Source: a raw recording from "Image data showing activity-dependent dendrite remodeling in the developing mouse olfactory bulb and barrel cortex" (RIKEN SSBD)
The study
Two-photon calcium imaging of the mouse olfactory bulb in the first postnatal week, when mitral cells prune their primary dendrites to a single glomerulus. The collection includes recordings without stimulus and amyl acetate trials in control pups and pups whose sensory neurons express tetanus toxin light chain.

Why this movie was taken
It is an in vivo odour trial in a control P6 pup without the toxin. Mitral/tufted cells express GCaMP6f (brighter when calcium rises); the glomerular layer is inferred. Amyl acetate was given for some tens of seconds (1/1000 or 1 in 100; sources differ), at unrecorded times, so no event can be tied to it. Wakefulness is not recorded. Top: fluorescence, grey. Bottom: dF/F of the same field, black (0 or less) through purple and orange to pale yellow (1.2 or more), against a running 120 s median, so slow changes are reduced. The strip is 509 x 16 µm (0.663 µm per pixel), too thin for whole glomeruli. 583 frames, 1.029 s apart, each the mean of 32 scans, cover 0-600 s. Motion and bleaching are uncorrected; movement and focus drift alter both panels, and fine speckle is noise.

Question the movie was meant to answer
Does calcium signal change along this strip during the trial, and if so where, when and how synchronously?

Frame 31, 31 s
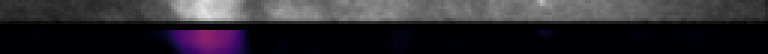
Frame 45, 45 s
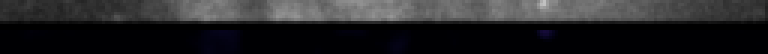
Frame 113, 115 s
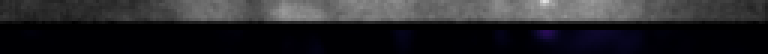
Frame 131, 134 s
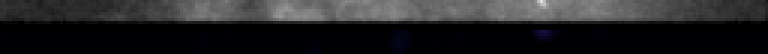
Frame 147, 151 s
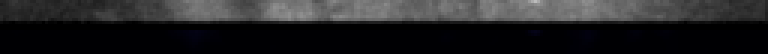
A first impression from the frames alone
One territory bursts on a near-exact 120 s clock, starting about 31 s after acquisition onset. Seen: large synchronous bursts with half-rises near 31, 151, 272, 392 and 512 s, all near or above the dF/F ceiling and confined to the same patch. They are also visible in raw fluorescence, so the 120 s running median did not create them. Inference: jitter below about half a second and a first onset just after a round 30 s suggest a protocol timer, most simply repeated odour delivery, with little loss of response over five repeats. If so, one territory at P6 responds selectively while its neighbours barely respond. No stimulus record confirms this, and clipping hides moderate adaptation.

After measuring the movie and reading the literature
Timed odour puffs probably drive one newborn smell patch
In one six-day-old mouse, one patch of the brain's smell centre about the size of a glomerulus lit up five times, 120 seconds apart to within about a tenth of a second, most likely because an odour was delivered by an automatic timer that the archive did not record.

What cannot be tested comes first: there is no valve log, blank-air trial or recording of this field without odour, so the cause of the bursts is inferred.

At postnatal day 6 mitral and tufted cells are finishing the choice of a single glomerulus, and the bulb already has glomerulus-specific spontaneous activity. Do five large bursts in one patch belong to that, or to the unlogged odour?

The bursts are real: 5 of 5 cycles, in one movie of one pup. A roughly 46 µm patch rises at 30.98, 150.88, 271.07, 391.05 and 511.03 s, a 120.03 s period with residuals of at most 0.1 s, unchanged by shift correction. Four reach the 1.2 dF/F ceiling; the fourth peaks at 1.02. Between bursts the patch mean never exceeds 0.08. The raw panel shows them, and no spliced frames were found, so neither the running baseline nor averaging of scans made them.

Spontaneous activity here is not so regular: no movie's other activity prefers 120 s. An external timer is the only plausible pacemaker, and odour the natural stimulus in a movie labelled an amyl acetate trial. Support from other fields is limited: a local step at the same phase is convincing in 1 of 3 (Image0006); Image0008 and Image0009 do not stand out from other phases. Air flow or a click would share the clock.

The confinement is largely as first described. Flanking rises are about 0.04-0.12, partly halo, and the right half of the strip is flat. Larger flanking values in a check came from an unknown display black level. Stability over repeats cannot be judged: four bursts are clipped, and the smaller fourth came with a displaced field.

Odour-evoked activity in the neonatal bulb is known; octanal drives it at P8-10. The primary paper could not be opened and may show these trials. What remains is one strongly responding P6 territory and a likely schedule, about 30 s and every 120 s.

That schedule exposed a lead. In the three other fields, activity is lowest at about 38-48 s and rises from about 49 s: 15 of 15 cycles in the raw panel, 14 of 15 in the dF/F panel and after motion regression, strongest at the true phase of 117. Against it, the windows were chosen on these data, single movies are mostly not significant, the main movie lacks it, and a motion proxy peaks at 49.4 s in two movies. Adult bulbs have OFF responses for which release from inhibition is suggested; whether odour silences and then releases pup activity needs valve logs and blank trials.

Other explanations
1) Spontaneous glomerular pacemaker: glomerulus-specific spontaneous activity is known at this age and seen here, but neighbouring and other-field activity has no preference for 120 s (rank 9-50 of 65 periods); residuals of at most 0.1 s over 5 cycles are implausible for it; about 0.03.
2) Non-odour part of a timed delivery (air flow, click, startle): shares the clock, so timing cannot exclude it. Selectivity speaks against it; no blank-air control; about 0.08.
3) Motion or focus: drift of up to about 15 px is real and alters burst 4, but onset times survive shift correction and px 410-740 is flat; depth shifts cannot be corrected in a strip; about 0.02.
4) Display, averaging or excerpting: the running 120 s median could not create raw-panel bursts; averaging 32 scans only limits time resolution; no splice found; a strip 16 µm deep cannot show the whole structure; about 0.02.

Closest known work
Nearest opened paper: PMC6354964 (passages). Same: olfactometer odour (octanal) evokes activity in the neonatal mouse bulb in vivo. Differs: P8-10, electrophysiology, no glomerular imaging. Left as new here: one P6 dendritic territory responding in 5 of 5 cycles and a recovered likely schedule. PMC11873734 (passages): same lab, glomerulus-specific activity at P3 and later, but spontaneous and not clocked. PMC13066794 (passages): adult mitral/tufted GCaMP6f, 5 s odour with 55 s intervals, ON and anticorrelated OFF responses, release from inhibition suggested; adult. PMC4585128 (passages): adult GCaMP2 glomeruli, 1 s pulses at least 2 min apart as controls. PMC5943276 (opened, no keyword match). PMC5613225 (abstract only).

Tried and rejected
Splicing or repeated frames (none in the decode). Shared spontaneous 120 s rhythm (not preferred in any movie). Whole-strip response at 31 s in the 3 other movies: not significant (p 0.08-0.21; a check likewise). Local step in Image0008 and Image0009: does not stand out from other phases. Post-odour quiet and rebound in the main movie: absent. Adaptation over five repeats: untestable. Raw-panel dF/F as a lower bound, and large flanking responses: withdrawn after a check. First script failed on an import.

